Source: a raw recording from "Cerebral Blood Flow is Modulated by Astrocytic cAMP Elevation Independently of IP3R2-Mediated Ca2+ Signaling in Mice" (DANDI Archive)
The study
The authors ask whether raising cAMP in mouse cortical astrocytes changes blood vessel diameter, and whether this needs calcium release through the IP3 receptor type 2. bPAC, a bacterial enzyme that makes cAMP under blue light, is expressed in astrocytes by AAV.

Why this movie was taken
It is one of many recordings, including control mice, IP3R2 knockouts, and awake or anaesthetised animals; it was not chosen for what it shows and may be uneventful. An awake male bPAC mouse, 10 weeks old, gets 1 s of blue light at 14.2-15.2 s; an even flash then is light leaking into the camera. Somatosensory cortex is seen from above with a one-photon macroscope. Left: fluorescence of a red astrocyte calcium indicator (brighter when calcium rises); vessels are dark, single cells are not resolved. Right: smoothed brightness change from the first 14 s (mid-grey none, white brighter, black dimmer; ±47.9%). Blood volume, movement and bleaching also change brightness; none is corrected. The clip is an excerpt, 0-89.4 s, 150 frames, each averaging 3 raw frames (about 0.6 s per frame). Scale not recorded; the view may be rotated or mirrored.

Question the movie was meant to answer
Does the astrocyte calcium signal change around the blue-light pulse, and if so when, where and in which direction?

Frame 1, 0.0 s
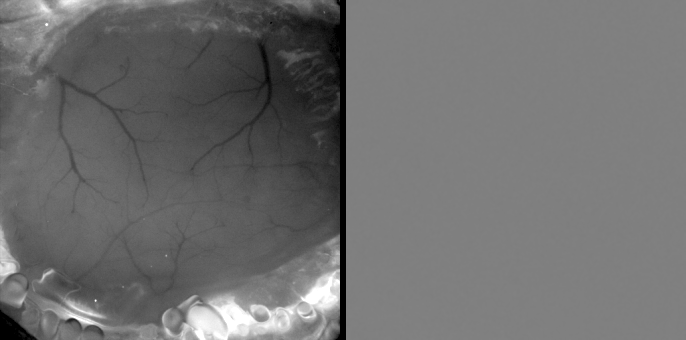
The astrocytes of the somatosensory cortex appear to be at rest, with the blue light still about 14 s away. Change from baseline is close to zero across the field, so no surge is under way, although small or single-cell events would be averaged out here.

Astrocytes tile the cortex and wrap its vessels with endfeet, placing them between neurons and blood supply. Their calcium indicator gives the diffuse glow across the window, pooled from many cell bodies, processes and endfeet, mostly in the upper layers. Branching pial vessels stand out dark because blood absorbs light and lacks the indicator; this view alone cannot securely separate arteries from veins. The very bright tissue and material around the rim is not a readout of cortical astrocytes.

In other work, astrocyte calcium rises largely when Gq-coupled receptors, such as those for noradrenaline, generate IP3 and open IP3R2 on the endoplasmic reticulum; in awake mice, arousal and movement can trigger this spontaneously. cAMP is a separate messenger, acting through PKA and Epac. By making cAMP directly, bPAC bypasses receptors and tests whether cAMP alone alters calcium. Vessel dilation could also dim the signal, because added blood absorbs light, so any later change needs that check.

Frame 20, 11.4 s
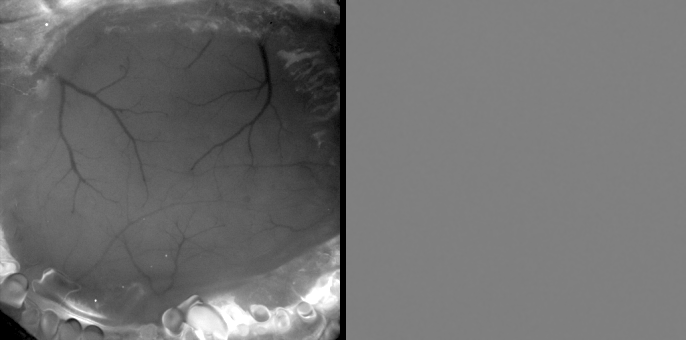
The astrocytes stay at rest through these 11 seconds: no field-wide calcium rise or fall, and no spreading wave, stands out above the flicker between frames. The change map stays near zero throughout. These frames help define its baseline, but a large, brief surge would still show; a change of a few percent could be lost on this display scale.

In other awake mice, noradrenaline released during arousal or locomotion can drive synchronous astrocyte calcium rises across the cortex. None is visible here, so the mouse was probably fairly calm, although its behaviour is not shown. The pial vessels keep the same course and roughly the same width, so no obvious swing in blood volume is hiding a calcium change. Any slight dark activity of bPAC would be part of this baseline and could not be seen. The light pulse, about 3 s away, will therefore reach a quiet network.

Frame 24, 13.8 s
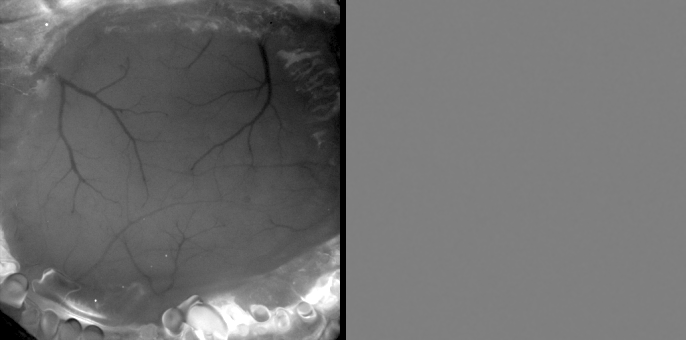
The astrocytes did not visibly change over these last 2.4 seconds before the pulse: the calcium indicator stays at its baseline level across the cortex, with no local rise, fall or spreading front, and the pial vessels keep their course and apparent width. The blue light, due about 0.4 s from now, therefore meets a network with no large calcium event already under way, so a clear, lasting change afterwards would be hard to blame on one that had begun earlier. A spontaneous arousal response that happened to start later would still be possible.

In the cells, calcium release and clearance are probably balanced, with the endoplasmic reticulum stores filled. cAMP itself is not measured, so its resting level is unknown. When the light arrives, the first even flash will report leaked light; astrocyte calcium has to be judged from what remains once the pulse ends.

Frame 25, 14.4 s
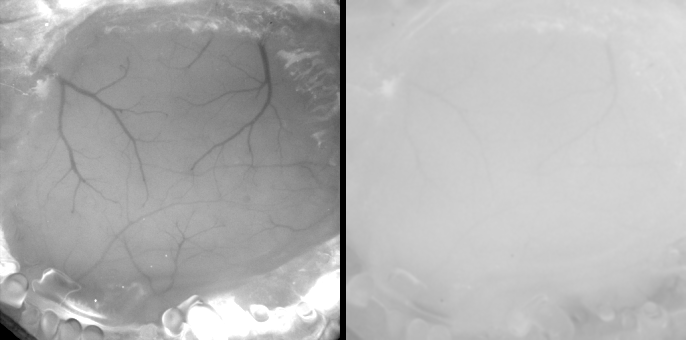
The blue light has reached the astrocytes, so bPAC has probably begun turning their ATP into cAMP, but this frame cannot show how their calcium responds. Brightness jumps by roughly a third within one frame, over cortex, pial vessels and the non-cortical rim alike. Astrocyte calcium could not rise in the rim material, so most of this step must be light leaking into the camera, and any real change in the indicator is buried beneath it.

The larger vessels brighten slightly less than the tissue around them, probably because haemoglobin absorbs blue light strongly. Their course and apparent width are unchanged, so this is not evidence of dilation.

In bPAC's light-sensing domain, a flavin absorbs the blue light and switches on the cyclase. In other work, the enzyme stays active for seconds after the light ends, so cAMP could keep building past the pulse. PKA and Epac would act downstream of that.

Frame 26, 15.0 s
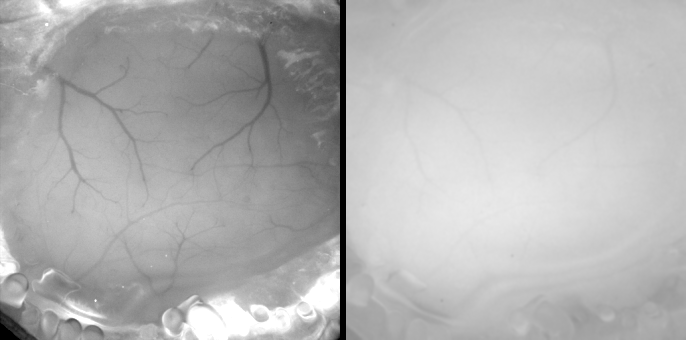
The cortical astrocytes may now be starting to raise their calcium, although the light pulse, due to end at 15.2 s, still contaminates this frame. Less leaked light reaches the camera now: the non-cortical rim falls back by about a quarter of its jump, and the upper-right cortex drops from about 32% to 26% above baseline. Central and lower-left cortex nevertheless climb, from about 30% and 27% to 35%. Less leak cannot brighten the cortex, so indicator signal worth at least 10% is probably already hidden beneath the flash, with no focal origin or travelling front.

Uneven illumination, or blue light directly changing the indicator's fluorescence, could mimic calcium; mApple-based red indicators such as jRGECO1a brighten transiently under blue light without any calcium (PMC4846379), and which indicator is used here is not stated.

The pial vessels keep their apparent width and stand out more in the change map because the surrounding tissue brightened more, so this is no sign of dilation.

If calcium is rising, cAMP acting through PKA or Epac could be promoting store release, but that is a guess. What persists after the light ends will decide.

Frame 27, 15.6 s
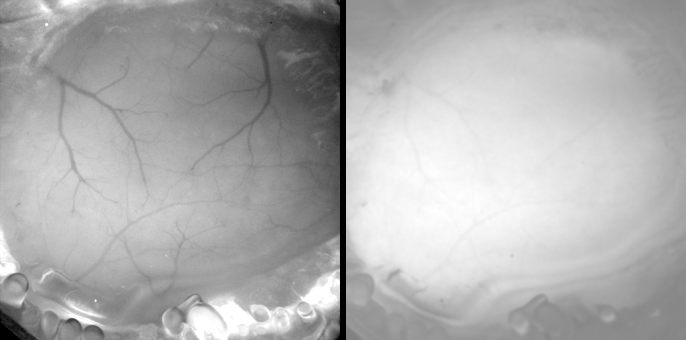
The astrocytes now very probably have raised calcium across the whole exposed cortex. As the light leak disappears, the non-cortical rim falls back to about 10% above baseline, yet central cortex climbs to roughly 40% and the lower left to 44%. This supports the earlier suspicion that indicator signal was growing beneath the flash. The rise is broad and graded, strongest over the central and lower-left cortex and only about 15% in the upper right, with no wave spreading from one point. That fits astrocytes being driven together by the light, with the gradient perhaps reflecting uneven illumination or expression.

One route is cAMP, through PKA or Epac, promoting calcium release or entry. Beginning within about a second is fast, but cAMP itself can be that quick: in neurons, cAMP-gated currents driven by bPAC peak about 1.2 s after a brief flash (PMC8522238). Blue light can briefly brighten some red indicators directly, and a startle could release noradrenaline. A control mouse given a 1 s pulse showed at most 1-2% once its leak ended, which speaks against both, although its leak was under half as strong and it is one animal.

The pial vessels keep their apparent width and the image stays in place, and added blood would dim the cortex, so neither dilation nor movement explains this rise.

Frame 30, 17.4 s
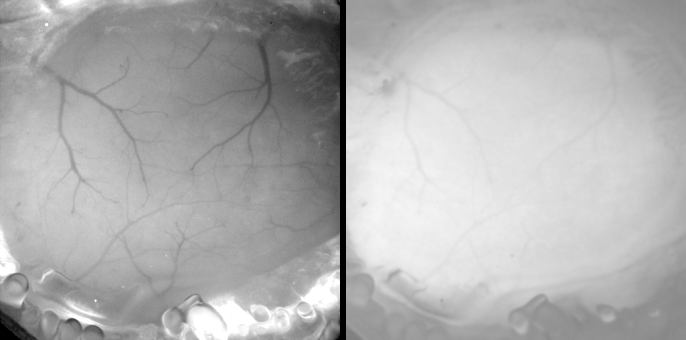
The astrocyte calcium rise very probably peaks about a second after the light ends, at 16.2 s, almost simultaneously across the cortex, then begins to decline while still covering it. Central cortex reaches about 45% above baseline; the lower left goes beyond the top of the change map, to roughly 51% in the fluorescence itself. By 17.4 s these have eased to about 36% and 42%. The cortex still brightened after the rim lost its leaked light, and the excess has lasted two seconds. This weakens, but does not exclude, a direct light effect on the indicator. A startle response is still possible.

The decline probably reflects calcium pumped back into stores or out of the cells, though bleaching or added blood could contribute. The pial vessels now stand out as darker lines in the change map, including the large one on the right. Their contrast against the tissue is still growing at 17.4 s, to about a quarter above its resting value, after calcium has begun to fall. Blood masking the indicator cannot alone explain that delay; a little added blood, arriving about a second after the calcium, would fit, but no clear widening is visible and changes of less than roughly a tenth could be missed.

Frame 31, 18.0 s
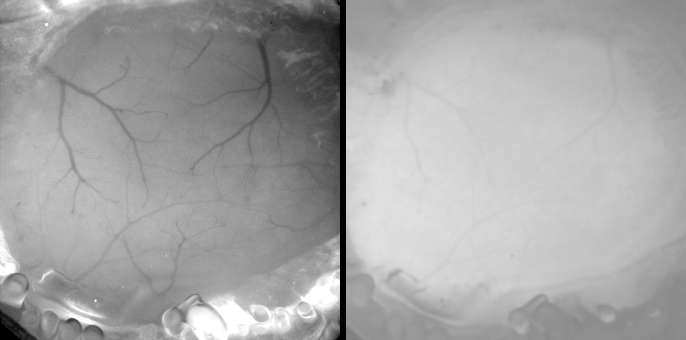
The astrocytes are now bringing their calcium down quickly and together. Over central and left cortex the indicator falls from about 40% to a little over 30% above baseline in 0.6 s, while the non-cortical rim changes much less. The whole field dims almost in step, with no retreating front, and the left side stays highest. The gradient of the rise is therefore kept, as expected if each region is recovering locally from its own peak.

Underneath, SERCA pumps are probably refilling the endoplasmic reticulum while plasma-membrane transporters export calcium, and release or entry has dropped below clearance. Calcium may be falling even if cAMP is still high, since cAMP is not measured.

Bleaching, which I suggested earlier as a contributor, now looks unlikely to matter much: the signal held steady for 14 s before the pulse. Added blood in the capillary bed could still deepen the fall, but the pial vessels show no clear widening and the dimming is not concentrated along them.

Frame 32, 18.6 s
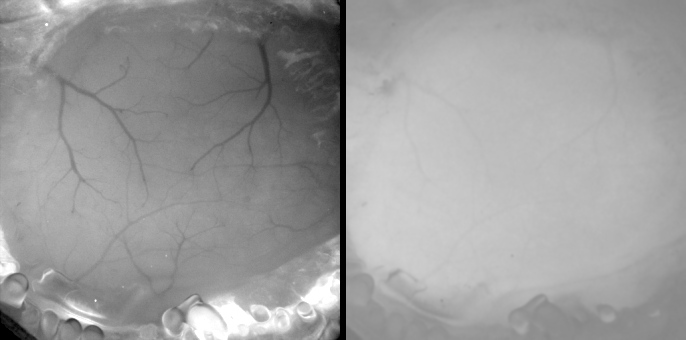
The astrocytes keep lowering their calcium together, and the indicator over central and left cortex falls from a little over 30% to about 25% above baseline. Each of the last two 0.6 s steps removed roughly a fifth of what remained. Two steps cannot define a curve, but this is what clearance would give if pumps and transporters worked in proportion to the remaining calcium, with little new release or entry. The left side still leads, and no second rise or retreating front appears.

The pial vessels are fading in the change map as the tissue dims, with no clear widening. Part of their dark outline is simply blood masking the indicator, so less of the rise was seen there. Their contrast is now past its own maximum, which came about a second after the calcium peak, so slight dilation or added blood following the calcium remains possible.

If bPAC is still making cAMP, that is not holding calcium at its peak; a brief startle-driven release would decay similarly.

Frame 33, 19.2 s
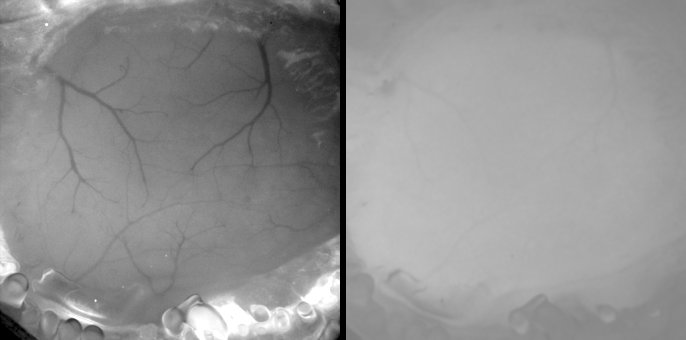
The astrocytes are still lowering their calcium across the whole cortex, and the indicator over central and left cortex drops from about 26% to 20% above baseline, less than half its peak. My earlier suggestion of proportional clearance now looks less secure: the last three steps each removed about 6-7 percentage points, closer to a straight fall than a slowing one. Pumps working near their top rate could give this, as could the indicator's own slow, non-linear response to falling calcium.

Blood gradually added to the capillary bed could also keep the signal falling briskly, by absorbing more light. The pial vessels show no clear widening and keep fading in the change map, so nothing here shows dilation directly. The upper right cortex is now nearest baseline, at about 9%, while the lower left stays highest, at about 23%, probably because that side rose further. If the cortex later drops below baseline, added blood or a true fall in resting calcium will need considering.

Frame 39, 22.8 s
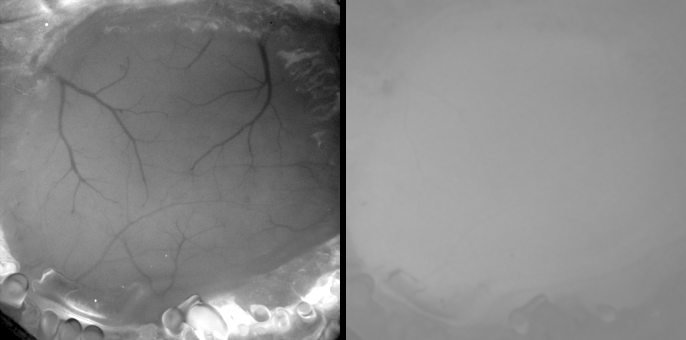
The astrocytes stop lowering their calcium quickly and briefly raise it again. The indicator over central cortex falls from about 17% to 13% above baseline by 20.4 s, recovers to nearly 17% at 21.6 s, then slips back to about 12% by 22.8 s. The straight fall I described at 19.2 s therefore did not continue, so pumps working near their top rate no longer explain the whole decay.

The recovery of 3-4 points is about ten times the frame-to-frame scatter before the light and is larger over cortex than over the rim, so it is a real bump rather than flicker. It peaks everywhere in the same frame, with no focal origin. Renewed calcium release or entry is the likely cause, perhaps because cAMP is still raised or the mouse became aroused; a fall in blood volume could add to it, since the pial vessels lose their extra contrast just then. The lower-left cortex still leads.

The pial vessels have almost vanished from the change map and keep their apparent width, so no lasting dilation is evident. Seven seconds after the light, the cortex is still above baseline.

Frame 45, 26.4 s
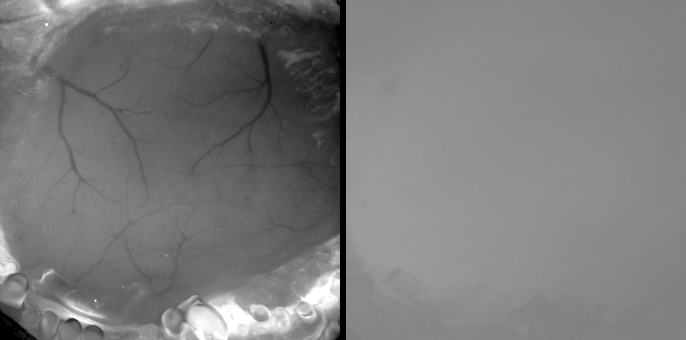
The astrocytes are now slowly clearing the calcium excess left after the fast phase. Over central cortex the indicator eases from about 12% to roughly 6% above baseline in 3.6 s, against 6-7 points per 0.6 s frame near 18-19 s. It does so unevenly: calcium holds near 11% from 23.4 to 24.6 s, then falls by about 5 points to 26.4 s. The whole field declines together. The upper right is already within a few percent of baseline, while the lower left, which rose most, still holds close to 10%, so the original gradient persists.

The recovery I noted around 21-21.6 s did not grow, so any renewed release was brief; the pause near 24 s may be a weaker one. Underneath, a slow tail could mean weak residual release or entry that fades as phosphodiesterases break down cAMP, or simply slow clearance and indicator unbinding; these frames cannot separate them.

The pial vessels have practically disappeared from the change map and keep their apparent width, so no dilation is evident. Diffuse capillary blood could still contribute to the dimming, but the cortex has not fallen below baseline.

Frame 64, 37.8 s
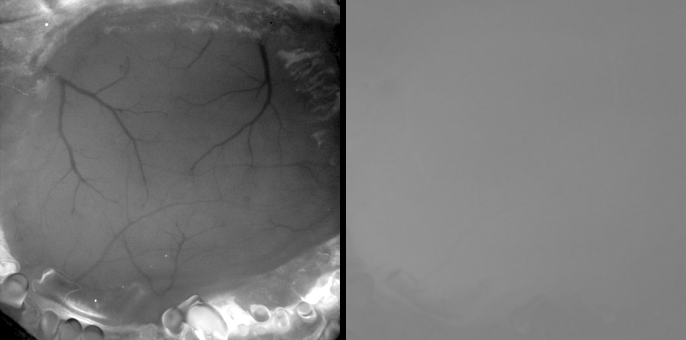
The astrocytes make one clear, broad calcium rise while their slow tail flattens underneath. Over central cortex the indicator dips to about 4% at 27.6 s, holds near 6-7% from 28.8 to 31.2 s, then climbs from about 4-5% to 10% at 33.6 s and returns to about 5% by 36.0 s. It ends at about 4%, against 6% at the start. The lower left still holds the larger excess and the upper right stays closest to baseline, and part of the excess outlasts the light by more than 22 s.

The 33.6 s rise is some ten times the scatter seen before the light, covers the whole cortex without a front, and is two to three times larger there than in the rim. A synchronous calcium rise, perhaps from arousal, is the most likely cause. A passing fall in blood volume could brighten the cortex too, but the vessels do not visibly narrow and the image stays in place.

Calcium resting slightly higher while cAMP decays is one possible cause of the plateau; lasting light-induced change in the indicator or slow baseline drift are others. The pial vessels keep their course and apparent width, so no dilation is evident.

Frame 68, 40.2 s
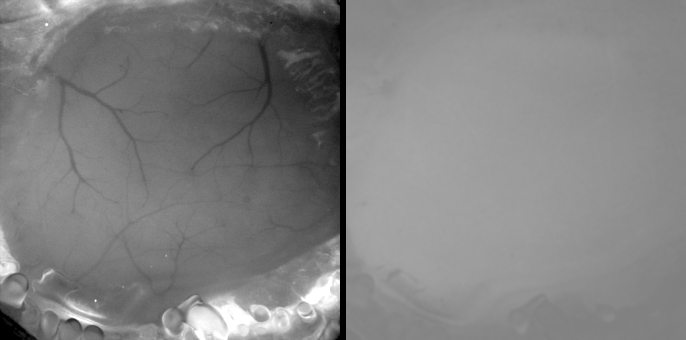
The astrocytes are probably raising their calcium again, this time about 25 s after the blue light ended. The indicator over central cortex dips to about 3% at 38.4 s, turns upward by 39.0 s, then climbs over the next two frames from about 4% to roughly 10% above baseline. The rise is broad, largest over left and central cortex, with no focal origin or front. The rim changes much less, so an even lamp fluctuation or new light leak is unlikely.

With no new pulse, a likely trigger is arousal or movement: in other awake mice, cortical astrocyte calcium follows changes in arousal even while the animal is stationary (PMC10089924), and noradrenaline released across the cortex can drive IP3-dependent release. The cortex itself does not visibly shift, and behaviour is not shown. Lingering cAMP might make the cells more responsive, but that is a guess. Reduced blood volume could also brighten the cortex, yet the pial vessels show no clear narrowing. The rise has nearly the same spatial pattern as the one at 33.6 s, so the two are probably events of the same kind.

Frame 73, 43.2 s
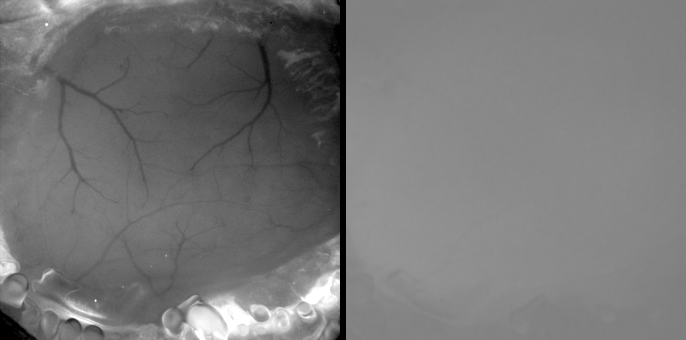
The astrocytes complete this smaller calcium rise and clear it within a few seconds. The indicator over central cortex climbs from about 10% to nearly 13% above baseline at 40.8 s, holds near that to 41.4 s, then falls to about 4% by 43.2 s. The left and lower left are highest; the right side peaks one frame later, too small a lag to call a front, and the rim changes less.

At under a third of the light-evoked peak, and with no new pulse, this probably reflects brief receptor-driven release, perhaps from arousal, ended as pumps outpaced it. It also shows that field-wide rises can occur without light, so a startle contribution to the first remains possible.

The indicator ends close to its pre-rise level, which fits full clearance, though blood added after the event could deepen the fall. The pial vessels gain a little contrast as the signal falls, about two seconds after its peak, a hint of such added blood, but show no clear widening.

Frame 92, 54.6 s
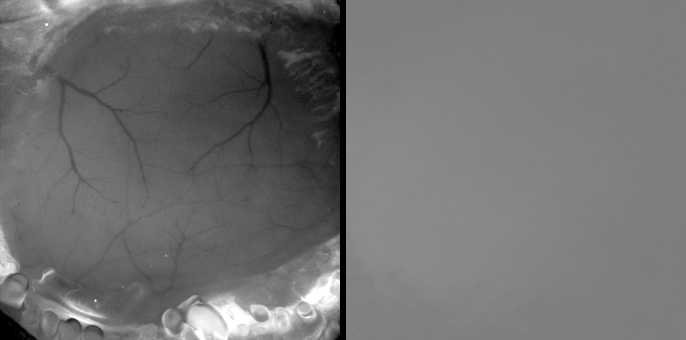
The astrocytes finish clearing calcium from this rise and settle close to their pre-light level. Over central cortex the indicator slides from about 4% to just below baseline by 46.8 s, drifts up to about 2% near 50.4 s, then wavers at 1-2%. The drift of 2-3 points is slow, broad and larger than the scatter before the light, but too small to assign to calcium rather than blood, so I do not count it as another event. The lower left still sits 2-5% above baseline while the right is about 1% below, so the original gradient persists weakly.

The excess I described at 37.8 s was therefore not lasting over most of the cortex, which argues against a permanent light-induced change in the indicator. Pumps have probably rebalanced release and entry, perhaps as phosphodiesterases removed the remaining cAMP, though cAMP is not measured. The rim is also drifting about 1% below its own baseline, so slow bleaching or lamp drift could offset a small calcium excess, as could added blood.

The pial vessels keep their apparent width, and the cortex does not fall clearly below baseline, so neither dilation nor a calcium undershoot is evident nearly 40 s after the light.

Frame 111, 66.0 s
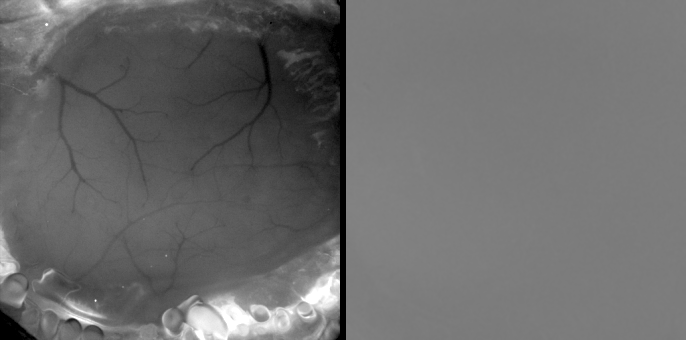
The astrocytes make another broad calcium rise and clear it within about five seconds, then return to their pre-light level. Over central cortex the indicator dips to about zero at 57.6 s, steps up to 2-3% by 58.8 s, climbs from 60.0 s to 7% above baseline at 61.2 s, stays there to 61.8 s, and is back at zero by 63.6 s. The lower left reaches 9%, the right about 4% one frame later, while the rim gains only 1-2 points. There is no focal origin or clear front.

The rise is many times the scatter before the light, and its pattern closely resembles the earlier unprompted rises and the decline after the pulse. With no light, brief release driven by arousal is the likely trigger, though behaviour is not shown. A passing fall in blood volume could add to it, but the pial vessels keep their apparent width and the image does not shift.

At 66.0 s central cortex sits about 2% below baseline, much as the rim does, so that small deficit is probably slow drift rather than lower calcium. The left-sided excess has almost gone, so any lasting effect of the pulse on resting calcium is too small to see here.

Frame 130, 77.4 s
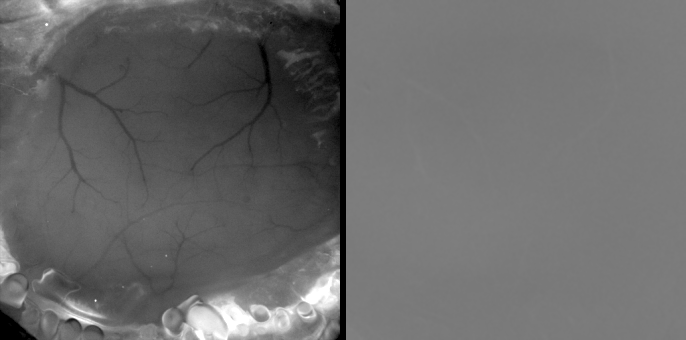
The astrocytes hold their calcium close to the pre-light level. Over central cortex the indicator wavers between about 1% and 4% below baseline, lowest at 69.0 s and at 76.2 s. These swings of 2-3 points are broad, have no focal origin or front and do not build. The rim has itself drifted to about 2% below its baseline, so roughly half of the deficit is probably slow bleaching or lamp drift, and I see neither a clear calcium rise nor a clear undershoot a minute after the light. Release, entry and pumping are probably back in balance.

What is new lies along the pial vessels: the large branching ones at upper left and right come to show as faint lines slightly brighter than the surrounding tissue in the change map, most plainly at 77.4 s, the reverse of their dark lines after the pulse. Their contrast against the tissue has been about 5% below its pre-light value since around 67 s. Slight constriction could do this, because less blood would mask the indicator beneath; indicator slowly dimming in the tissue around them could do the same. Their apparent width has not clearly changed overall, so constriction remains a guess.

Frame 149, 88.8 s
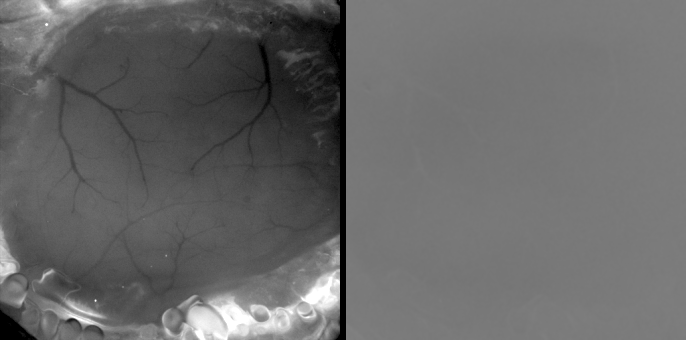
The astrocytes keep their calcium near the pre-light level, with a slight sag late on. From about 82.2 s, the indicator over upper and central cortex settles about 4% below baseline and stays there to 88.8 s, without a focal origin or front. The sag is well above the scatter seen before the light, but the rim is also about 2% low, so at least half of it is probably slow bleaching or lamp drift. The remaining 2% could be lower resting calcium or a little added blood, and I would not call it a calcium undershoot.

The brighter vessel lines I noted at 77.4 s vary in clearness but do not go away: the vessels' contrast stays about 6% below its pre-light value, while their widths show no consistent change. The image has not shifted and the rim is no less sharp, so movement or lost focus is unlikely. Slight constriction, or slow dimming of the indicator around the vessels, remains possible.

More than 70 s after the light, release, entry and pumping are probably balanced again. Overall, this mouse showed one large, cortex-wide rise peaking just after the pulse, then smaller ones near 34, 41 and 61 s. The timing links the first to the light, but this recording alone cannot separate cAMP from startle or a direct effect on the indicator.

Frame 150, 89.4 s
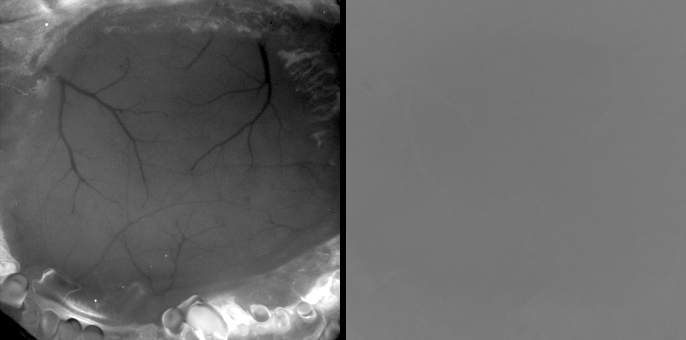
The astrocytes did not visibly change their calcium over this last 0.6 s. The indicator stays within a few percent of baseline, with the late sag over upper and central cortex still present at about 4%, roughly half of it shared by the rim. No new rise, front or local event is under way as the excerpt ends, so calcium release and entry are probably still matched by pumping.

The pial vessels keep their course and apparent width, and remain slightly brighter against the tissue than before the light. That is too small and indirect to count as good evidence of constriction, and a diameter change smaller than this view resolves could be missed.

The cells therefore end about 74 s after the light near where they began, and any lasting effect of the pulse on resting calcium is too small to see. Control mice without bPAC given the same light would test for startle or a direct indicator effect, and IP3R2 knockouts would test the release route.

